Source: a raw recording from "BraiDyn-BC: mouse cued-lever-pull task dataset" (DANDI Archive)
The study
25 water-restricted, head-fixed mice were trained over 15 sessions to pull a lever with the right forelimb within 1 s of a tone and hold it for a water drop, while the dorsal cortex was imaged. The collection was made to relate cortex-wide activity to movement and to behavioural change during learning.

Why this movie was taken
It is an unselected excerpt from training day 5 in one awake female (VGluT1-Cre::Ai162, 115 days old). GCaMP6s in excitatory neurons reports population calcium, not single cells, through the intact skull. Olfactory bulbs are at top, visual cortex at bottom, left hemisphere on the left. Left panel: blue-excited fluorescence, fixed contrast. Right panel: blue minus violet dF/F (reduces blood-flow signals; some remain on vessels), against each pixel's 25th percentile in this clip, -5.5% (black) to +20% (white). Each frame averages 9 raw frames (about 0.3 s), so faster events blur; 0-59.4 s, no spatial scale. Tones (0.2 s), each followed by a successful pull: 3.9, 12.0, 21.3, 31.0, 40.7, 51.7 s. Water: 4.3, 12.5, 21.8, 31.6, 41.2, 52.3 s. Licking and body movement accompany pulls; some pulls fall outside trials.

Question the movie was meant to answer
Does activity across the dorsal cortex change around tones, pulls, licking and water, and if so where and when?

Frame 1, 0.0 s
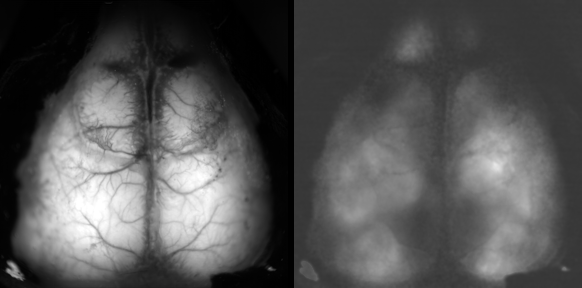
The excitatory neurons of the mouse's dorsal cortex are being filmed through the intact skull, from frontal motor areas through limb, trunk and whisker somatosensory cortex to visual cortex, with retrosplenial cortex along the midline and the olfactory bulbs in front. When these neurons fire, calcium enters and GCaMP6s brightens, so each patch reports the summed activity of many cell bodies and processes, smoothed by the slow decay of the sensor. Thalamic input, links between areas and across the callosum, and arousal normally shape these maps. The test is whether tone, right-forelimb pull, licking and water each recruit particular areas, with the left hemisphere expected to handle much of the right limb's control and sensation.

No tone has sounded yet, but the cortex is already active. Calcium is raised over somatosensory cortex on both sides, most strongly in a right-sided focus probably in limb or trunk cortex, and over both visual areas and the left olfactory bulb. Retrosplenial cortex stays near its own low baseline, which does not mean silence. The right-sided bias argues against a simple right-forelimb pull; left-body movement or posture, or spontaneous activity, could explain it, but one frame cannot separate these.

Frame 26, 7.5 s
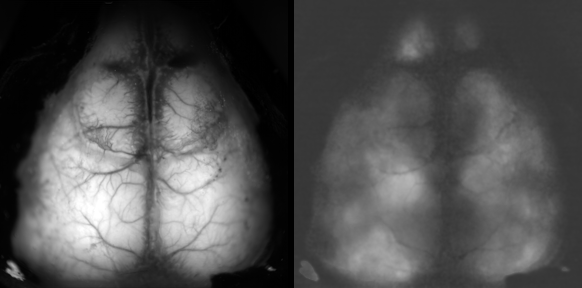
The first trial turns a quiet front half of cortex into a broad, two-sided active state. Before the tone, excitatory neurons in frontal and somatosensory cortex fell toward or below baseline within about 2 s and stayed low, matching the recorded stillness, while visual cortex stayed active.

At 4.2 s, just after the tone and the start of the pull, already active visual cortex jumps on both sides to near the display ceiling as frontal and somatosensory cortex begin to rise together. This may combine tone, arousal and movement onset. By 5.1 s visual cortex is falling, and calcium is high across frontolateral motor and adjoining somatosensory cortex on both sides, stronger on the right. Right-forelimb control alone would favour the left; licking, recorded from 4.1 s, probably contributes, since it engages both anterolateral motor cortices in other mouse work. The bright midline vessels are residual blood signal, not neurons.

Activity then moves back: frontal cortex fades by 7.5 s, just after the lever is released and licking stops, while medial somatosensory patches, probably hindlimb or trunk, persist and the left one strengthens, suggesting continuing body movement or posture. The olfactory bulbs, low before the tone, recover by 6.3 s, perhaps with sniffing.

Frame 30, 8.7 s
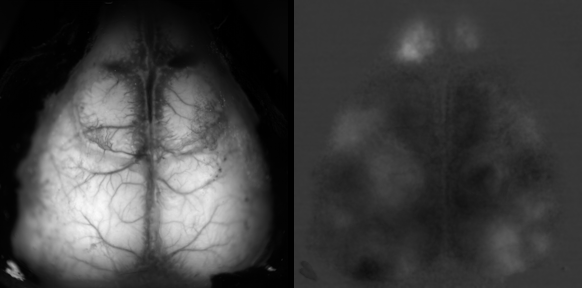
The cortex drops out of its post-trial active state in about 1 s, more than 3 s before the next tone. The two medial somatosensory patches, probably hindlimb or trunk, fade first. Visual cortex holds until about 8.1 s, then falls, most on the left, where part of it ends below baseline while a right-sided patch persists. By 8.7 s much of frontal, medial and retrosplenial cortex is also below baseline, leaving weak activity in anterolateral somatosensory cortex, perhaps the face or forelimb area, more clearly on the left.

A fall this fast across many areas fits a shared loss of drive, probably as movement and arousal subside, with GCaMP6s decay slowing its apparent course. Imperfect blood correction could deepen the dip. Unlike the pre-tone lull, this one includes much of visual cortex.

The olfactory bulbs stay bright, especially the left, so their neurons are not following the cortical drop; continued sniffing could sustain them.

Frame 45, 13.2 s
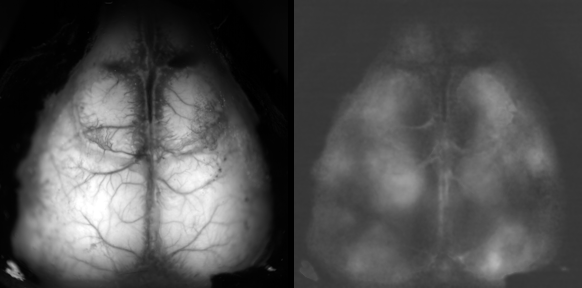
The cortex first sinks into a deep rest-like state, then the second trial reverses it. Right visual cortex brightens briefly at 9.0 s, but from 9.6 to 10.8 s excitatory neurons across somatosensory cortex on both sides lie far below baseline, at the display floor. Retrosplenial cortex instead rises in a matched pair along the midline, weakly near 9.6 s, dipping at 10.2 s, then climbing to a peak near 11.1 s, almost 7 s after water. The body-movement sensor is low and the lever and spout are untouched, so the animal is nearly still. The olfactory bulbs also fall below baseline by 10.2 s, so they follow the drop late rather than escaping it.

Frontal cortex rises slightly from 10.8 to 11.4 s but is back below baseline by 12.0 s as the tone starts, so it does not build into the trial; a brief spontaneous arousal could explain it. The somatosensory trough becomes shallower over the same period.

After tone, pull and water, frontolateral motor and somatosensory cortex start to rise on both sides at 12.3 s and are strong by 12.9–13.2 s, repeating the first trial's pattern without its large visual jump, while retrosplenial cortex is no longer prominent. The left medial somatosensory patch now exceeds the right, consistent with right-body feedback, and right visual cortex also strengthens.

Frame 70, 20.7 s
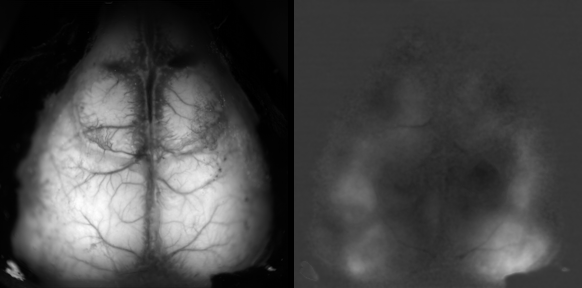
The second trial's response outlasts the water by more than 4 s, then gives way to a posterior-dominated quiet state before the next tone. As in the first trial, activity shifts backward: by 14.4 s frontal cortex weakens, especially on the left, while the medial somatosensory patches, probably hindlimb or trunk, strengthen. The right patch catches up at 15.6 s, but the left leads again at 16.2–16.5 s, so the left bias recurs through the pulling period and remains compatible with right-body feedback. A second recorded pull, outside the trial, runs from 15.9 to 16.4 s with licking; probable forelimb cortex peaks on both sides at 16.2 s, while right visual cortex is low.

By 18.3 s, about 2 s after release and the last lick, the medial patches have collapsed, but both anterolateral sensorimotor areas and the olfactory bulbs remain active. Licking no longer explains this; other facial movement or sniffing could. These areas then fade too. By 19.5 s, as body movement falls to very little, visual cortex is strongly active, more on the right, with lateral somatosensory cortex, probably whisker area; both persist at 20.7 s. Retrosplenial cortex stays low, so this lull differs from the one near 11 s and resembles the visual-active state before the first tone.

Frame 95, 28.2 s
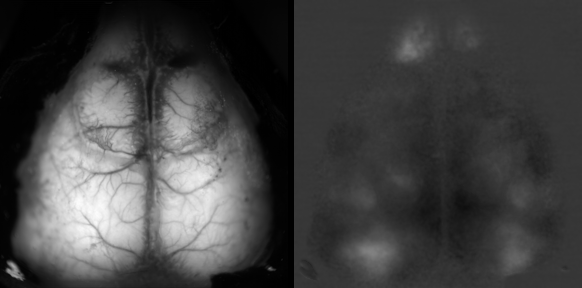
The third trial again moves cortex from a visual-dominated lull into a broad sensorimotor state. Visual cortex fades from 20.1 s, mostly before the tone, so its low level is not a tone-evoked drop. At 21.9 s, 0.6 s after the tone, excitatory neurons in frontal and somatosensory cortex are active on both sides. A left central patch, probably limb cortex, is stronger than its right partner, as right-forelimb feedback would predict.

By 23.1 s the response sharpens into frontolateral motor cortex, stronger on the right, the medial hindlimb or trunk patches, stronger on the left, and a lateral focus on each side, probably face or mouth cortex. The frontolateral and lateral foci persist to 24.6 s, matching licking recorded until 24.9 s.

The olfactory bulbs and visual cortex rise later, left visual cortex peaking near 25.5–25.8 s. The medial patches peak with them at 25.5 s, as the mouse pulls the lever again, then fade, left first, so the right briefly leads from 26.7 s, around the last short pull. By 28.2 s sensorimotor activity has collapsed. Visual patches and bulbs stay active but retrosplenial cortex is below baseline, so this lull lacks the retrosplenial rise seen near 11 s.

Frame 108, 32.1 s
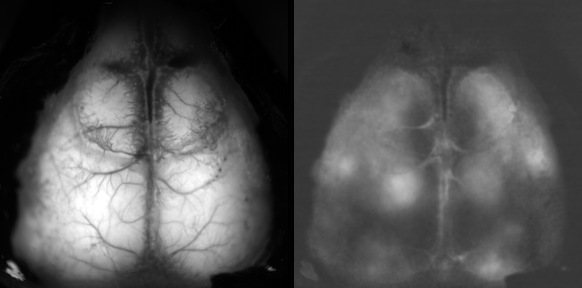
The fourth trial recruits limb, frontolateral and face areas almost together, after a smaller limb and trunk rise that came before the tone. Excitatory neurons in paired lateral patches, probably whisker cortex, rise to 29.4 s and then weaken, while visual cortex stays active. The olfactory bulbs fall below baseline by 30.0 s but recover by 30.9 s.

The medial hindlimb or trunk patches rise from 30.0 s, left more than right, peak at 30.6 s and are already declining when the tone sounds at 31.0 s. A medial frontal pair, perhaps secondary motor cortex, is faintly active with them. No pull or lick is recorded then, so a small postural adjustment or preparation is possible; in other lever-pulling mice, limb cortex carries information about a coming pull before it starts [PMC9671502].

From 31.5 s, once pulling and licking have begun, medial, probable forelimb, frontolateral and lateral face or mouth areas all climb within the same frames, around the water at 31.6 s, and are strong by 32.1 s, frontally stronger on the right. No limb-first order can be resolved after the tone. The left medial patch intensifies most; its repeated bias strengthens the case for right-body feedback. The bulbs fall again.

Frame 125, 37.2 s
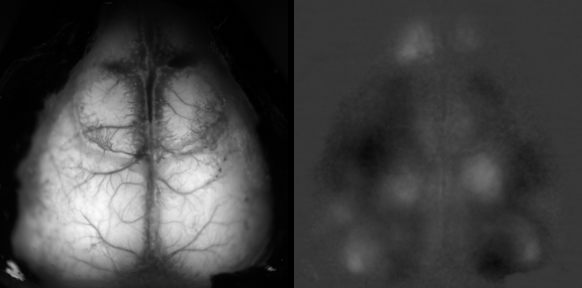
The fourth trial's response moves from licking-related areas to body and whisker cortex, then collapses about 5 s after water. Excitatory neurons in frontolateral motor cortex and the lateral face foci weaken by 33.0 s, the frontal signal staying higher on the right. The medial hindlimb or trunk patches stay strong on both sides and by 34.8 s merge with neighbouring activity, probably forelimb cortex, as visual cortex dips, most on the right. The recorded lever hold to 35.0 s, a second pull at 35.4–35.8 s and strong body movement fit this sustained activity.

By 36.3 s, half a second after the last release, lateral patches, probably whisker cortex, and visual cortex have risen on both sides and the olfactory bulbs peak, perhaps with whisking and sniffing. Within 0.9 s anterolateral sensorimotor cortex falls below baseline, deepest on the left, as does part of right visual cortex. The medial patches survive, unlike in the first trial's collapse, so areas leave the active state in no fixed order. Their bias holds to the left while the lever is pulled and switches to the right only from 36.3 s, much as it did late in the third trial, so a left bias during pulling and a right bias afterwards is possible.

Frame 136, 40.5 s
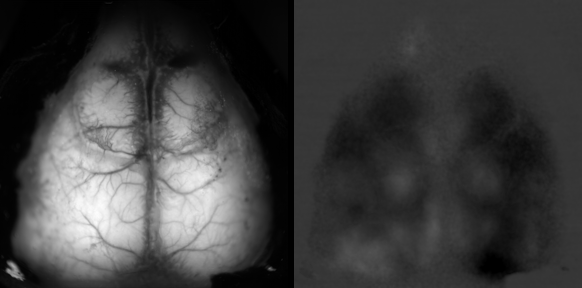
The cortex passes through a second retrosplenial-dominated state, then quiets further as the fifth tone approaches. By 37.8 s, about 2 s after the last pull, the medial hindlimb or trunk patches have collapsed, while excitatory neurons in paired retrosplenial cortex, a medial frontal strip and visual cortex rise together, retrosplenial cortex peaking at 38.1 s. Anterolateral sensorimotor cortex sinks deeper, most on the left, and the olfactory bulbs lose their activity. This repeats the retrosplenial–sensorimotor opposition seen near 11 s, again 6–7 s after water, and recorded body movement falls to very little; visual cortex now joins in.

Right visual cortex largely fades by 38.4 s, but the left stays active beyond 39.6 s, so the two sides separate. The somatosensory trough fills in gradually. At 39.6 s retrosplenial cortex rises again, strongest on the left and only moderately below its first peak there, with the right medial patch. Frontolateral cortex, briefly at or just above baseline around 39.0–39.6 s, then falls below it with lateral cortex on both sides by 40.5 s, just before the tone, leaving faint medial patches. As before the second tone, the small frontal rise does not lead into the trial, which argues against steady anticipation.

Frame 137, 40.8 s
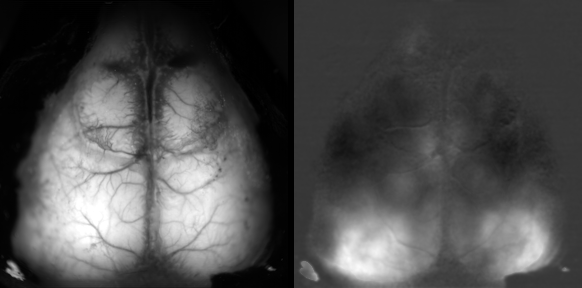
Visual cortex fires a sudden burst on both sides just after the fifth tone (40.7 s) and as the pull begins (40.9 s), before any broad motor response. Within about 0.3 s its excitatory neurons go from weak activity on the left and a patch well below baseline on the right to strong activity, near the top of the display range on the left; retrosplenial and posterolateral somatosensory cortex rise more modestly. Such a fast, paired rise points to strong shared input, perhaps an arousal or movement-onset signal, something seen, or a spontaneous event. Visual cortex also jumped after the first tone, but the second, third and fourth tones brought no comparable jump, so the tone alone is a poor explanation.

Frontolateral and lateral face cortex stay below baseline, so licking-related recruitment has not begun. A small medial frontal pair, probably motor cortex, brightens, more on the left, perhaps as the pull starts. Paired light-dark vessel edges reveal slight brain movement, perhaps a small body twitch, which makes this small rise less certain but cannot produce the broad visual burst.

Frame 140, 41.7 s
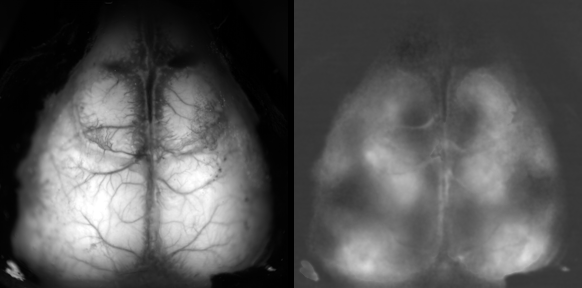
The fifth trial replaces the visual burst with the broad sensorimotor state. By 41.1 s, around water delivery and just after pulling and licking begin, excitatory neurons in frontolateral motor and somatosensory cortex have risen from below baseline on both sides, while visual cortex has already dimmed. Trunk, limb and frontolateral areas rise almost together, as in the fourth trial, so no fixed order of recruitment can be resolved.

The rise continues to 41.7 s. Frontolateral motor cortex is again stronger on the right, probably with licking. On the left, a compact focus just anterolateral to the medial patch, probably forelimb cortex, stands out more than its right counterpart, as right-limb feedback would predict. Probable whisker cortex stays low, so recruitment is selective rather than uniform arousal. The olfactory bulbs, mainly the left, fall slightly below baseline, as in trial four.

Visual cortex dims to 41.4 s, then partly recovers, more on the right. The small medial frontal pair seen at tone onset has vanished, leaving that region low, so it was brief at most and may have been brain movement.

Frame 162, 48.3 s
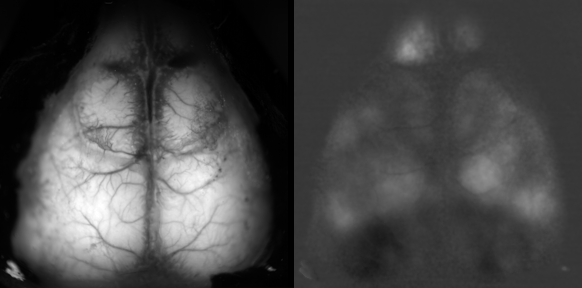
The fifth trial leaves the cortex in a long sensorimotor state that is still fading about 7 s after water. By 42.9 s visual cortex has collapsed on both sides, while the left medial hindlimb or trunk patch peaks and paired lateral foci, probably face or mouth, stand out. Frontolateral motor cortex holds better on the right, as in trial four, and by 45.0 s, as the long pull and licking end, activity strengthens again in probable forelimb cortex.

After the limb and trunk areas fade by 46.5 s, excitatory neurons across frontal and somatosensory cortex brighten again on both sides at 47.1 s, with no tone or water. The mouse pulls and licks then, from 46.8–46.9 to 47.5 s. Frontolateral cortex is already climbing at 46.5 s, while the medial patches are still at their low point, so frontal activity leads this uncued movement by about 0.3 s. The right medial patch now dominates, having overtaken the left near 45.9 s, even though the right limb pulls; bilateral posture or left-body movement must therefore contribute.

By 48.3 s that patch and probable whisker cortex outlast the frontal areas, and the olfactory bulbs stay active, perhaps with whisking and sniffing. Visual cortex is below baseline, most on the left, and retrosplenial cortex has not risen, so this is not the earlier retrosplenial-dominated state.

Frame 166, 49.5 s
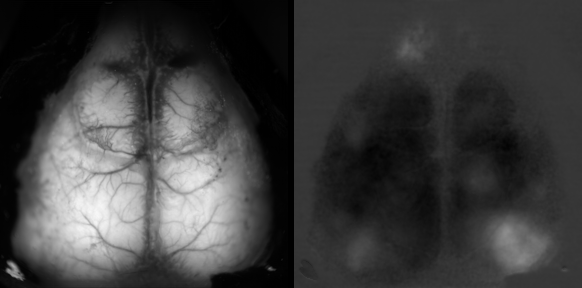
The cortex finally leaves its prolonged sensorimotor state, about 2 s before the next tone, and right visual cortex becomes active as the rest falls silent. From 48.6 to 49.2 s excitatory neurons in frontal, lateral somatosensory and probable whisker cortex drop together below baseline. The medial hindlimb or trunk patches hold out longer, the right one last, leaving only a trace at 49.5 s. Such a broad fall again suggests shared loss of movement or arousal drive. Retrosplenial cortex falls too, so the retrosplenial rise is not a necessary part of quieting; this resembles the drop at 8.7 s.

Right visual cortex recovers against this trend, first as a faint arc at 48.6–49.2 s, then as a strong, filled patch within 0.3 s. The left side brightens only weakly, unlike the paired burst at 40.8 s, so a one-sided visual input or local spontaneous activity is possible. No tone accompanies it. The olfactory bulbs fade, the right first, perhaps as sniffing eases.

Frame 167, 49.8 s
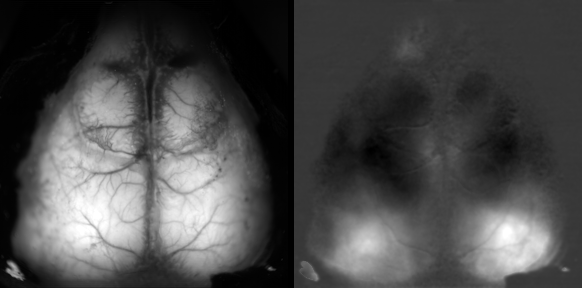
Visual cortex fires a paired burst nearly 2 s before the next tone, with the right side leading the left by about 0.3 s. Excitatory neurons on the left go from weak to strong activity in one frame, while the right patch, already active, spreads and brightens near its front edge. This weakens my earlier idea of a one-sided visual input: shared drive from arousal, small movements or something seen in both eyes, or a spontaneous event, fits better. The resemblance to the burst at 40.8 s, now without a tone, further weakens a tone response.

Retrosplenial cortex and a small medial pair, perhaps medial motor cortex, recover from below baseline to slightly above it. The right medial hindlimb or trunk trace vanishes, and lateral sensorimotor cortex stays deeply low on both sides, so this is not the licking or pull pattern. Faint vessel edges suggest slight brain movement, which could exaggerate the small midline rise but not the visual burst.

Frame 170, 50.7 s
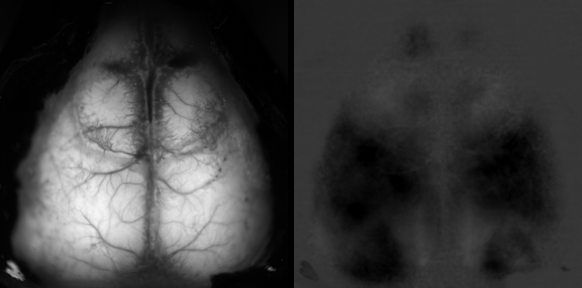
The visual burst collapses within about 0.6 s, and posterior cortex enters a broad lull about 1 s before the sixth tone. By 50.1 s excitatory neurons in visual cortex have lost much of their signal on both sides, the left faster. By 50.4 s part of left visual cortex is below baseline, and by 50.7 s part of the right follows. With slow GCaMP6s decay, so steep a fall implies that firing dropped abruptly, though imperfect blood correction could deepen the undershoot.

The somatosensory trough deepens and, by 50.7 s, spreads laterally into probable whisker cortex. The olfactory bulbs also fall below baseline, consistent with less sniffing, and the body-movement sensor is low. Only slender paired strips beside the midline, probably lateral retrosplenial or medial visual cortex, stay slightly raised, far weaker than the retrosplenial rise near 11 s.

Frontolateral cortex instead recovers to around or just above baseline. Small rises of this kind also came and went before the second and fifth tones, so it gives little evidence of anticipation.

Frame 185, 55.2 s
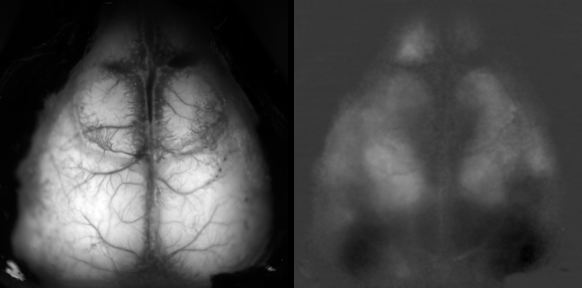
The sixth trial follows another paired visual burst, which this time begins before the tone. At 51.3 s excitatory neurons in visual cortex surge from near baseline on both sides, about 0.4 s ahead of the tone at 51.7 s, while somatosensory cortex stays low. The surge is already fading at 51.6 s as retrosplenial cortex rises, peaking near 51.6–51.9 s at roughly the height it reached after the fourth trial. The tone therefore cannot have caused the burst. Slight brain movement accompanies it, so a small body movement or arousal is plausible.

By 52.2 s, around water and just after pulling and licking begin, visual activity has largely faded and frontal and central cortex rise together; probable whisker cortex stays low. The lateral face or mouth foci then sharpen and, at 53.7 s, outlast left frontolateral cortex, as the continuing licking could explain. The olfactory bulbs recover, the left more strongly.

After dimming by 54.6 s, sensorimotor cortex rises again at 55.2 s, strongest in left medial and probable forelimb cortex, with visual cortex deeply low. A second recorded pull, from 54.9 to 55.4 s, matches this rise, and its left bias is what right-limb feedback predicts.

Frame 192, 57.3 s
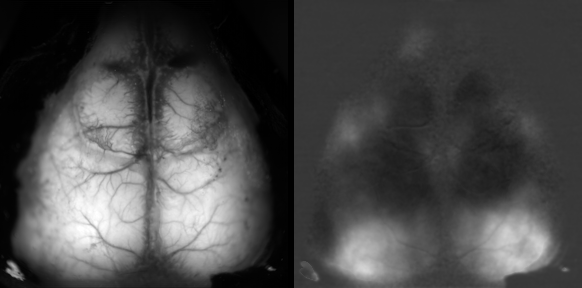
The sixth trial's sensorimotor state collapses about 5 s after water and 1 s after the last pull, and visual cortex then fires another paired burst with no tone. Excitatory neurons in the medial hindlimb or trunk patches fade between 55.8 and 56.4 s, the left faster, so the left bias seen during the pull ends and the two sides become nearly equal, without the clear right lead of trials three to five. Anterolateral areas, probably face or mouth, last longest, mainly on the left, as lingering orofacial movement could explain, although licking stopped at 55.1 s. The olfactory bulbs dim together with this decline.

By 57.0 s posterior cortex, including retrosplenial, is below baseline. Within 0.3 s visual cortex then surges on both sides, while somatosensory cortex stays in its trough. The bursts at 40.8, 49.8 and 51.3 s also came while somatosensory cortex was low, so they probably belong to a quiet state or its interruption, perhaps by a brief arousal, a small twitch or visual input, more than to the tone. A weak anterior midline rise accompanies it, but vessel edges show slight brain movement, as in those bursts.

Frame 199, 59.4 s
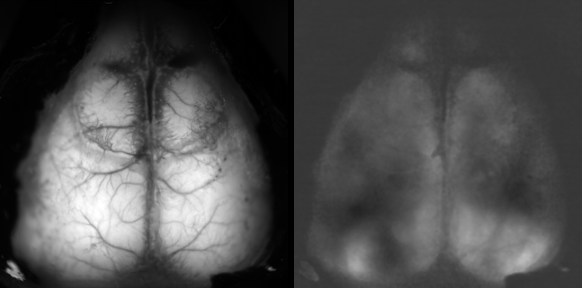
The sensorimotor cortex sinks into its deepest late trough while a third retrosplenial-dominated state appears about 6.5 s after water, then both give way abruptly. By 57.9 s the visual burst has faded, the left side faster, and by 58.2 s excitatory neurons across somatosensory cortex lie near the display floor, with the olfactory bulbs below baseline too; the body-movement sensor is low.

From 58.5 s visual cortex re-fires without a tone, broadly on the right but split on the left by a low central zone. Paired retrosplenial and medial frontal strips rise with it, and retrosplenial cortex peaks near 59.1 s, as it did at 38.1 s.

Within another 0.3 s frontal and somatosensory cortex rise to slightly above baseline on both sides, the bulbs recover, and the retrosplenial signal weakens. No tone or water occurs, but a lever pull and a spout contact are recorded at 59.3 s, so the recovery fits the onset of an uncued movement. Its uniformity leaves room for residual blood or motion signal, and the clip ends before a licking-like frontolateral pattern could emerge.

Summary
Excitatory neurons of the dorsal cortex moved between whole-cortex states rather than staying quiet until a trial. Shared drive from thalamus, arousal and long-range connections probably coordinates the two hemispheres; here GCaMP6s showed mostly paired patterns. Each trial was followed by a bilateral sensorimotor state, with frontolateral motor cortex, medial hindlimb or trunk patches and lateral face or mouth foci prominent to varying degrees. It lasted as long as the mouse kept pulling and licking, including pulls outside trials, and fell to half about 0.7–1.6 s after the last pull, 4–7 s after water. Over the clip its strength followed the recorded body movement closely (r about 0.8), whereas visual and retrosplenial signals did not.

Quiet periods took several forms: visual-dominated (20.7 s), retrosplenial-dominated with a deep somatosensory trough (peaks at 11.1, 38.1 and 59.1 s), or low across most areas (50.7 s). Visual cortex fired brief paired bursts while somatosensory cortex was low, mostly late in the clip. The final recovery at 59.4 s coincides with a recorded uncued pull and lick. Pulls, licks and body movement were recorded; arousal, whisking and sniffing are inferred.

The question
Partly answered. Activity clearly changes around trials: frontal and somatosensory cortex rise on both sides within about 1 s of the tone, together within the time resolution; a limb and trunk rise before the fourth tone was a separate event. The movie does not separate causes, because tone, pull, licking and water fall within about 0.6 s and frames span 0.3 s, but uncued pulls (near 16.2, 25.5, 47.1 and 55.2 s) bring similar activity, so movement is a large part. Frontolateral cortex is stronger on the right in every trial. The medial patch is on average stronger on the left during all six main pulls, clearly in trials two to five, as right-limb feedback predicts, but one uncued pull (47.1 s) reverses it. Visual bursts before or without tones (49.8, 51.3, 57.3 s) argue against a simple tone response, although visual cortex also jumped just after the first and fifth tones. Six successful trials, without failures or behavioural video, cannot address learning.

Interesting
1. Visual cortex bursts on both sides during somatosensory troughs (40.8, 49.8, 51.3, 57.3 s). Each coincides with a tiny brain displacement, among the largest of the clip, so a twitch with arousal is a good candidate; in other mice brief whisking bouts come with whole-body twitches and pupil dilation [PMC13326863]. The same mouse, resting before training, shows similar bursts without tones. Visual input or spontaneous activity remains possible. I am confident of the bursts, not of their cause. Pupil and face video, complete darkness and more sessions would test it.

2. Retrosplenial cortex peaks opposite somatosensory cortex 6.5–7 s after water in three trials, but a comparable rise near 51.8 s just precedes a trial. In this mouse's resting and day-3 clips retrosplenial and medial somatosensory signals tend weakly to rise together, so the opposition is not a general rule. I have moderate confidence in it here; blood signal could deepen the trough. Aligning movement and pupil records, and imaging calcium-insensitive GFP controls, would help.

3. The medial patches shift from left to right bias late in trials three to five (about 26.7, 36.3 and 45.9 s), near the end of pulling. This could reflect changing posture or left-body movement. I have low to moderate confidence, since trials one, two and six show no clear switch. Limb tracking, mapping by limb stimulation and left-forelimb pulls would test it.

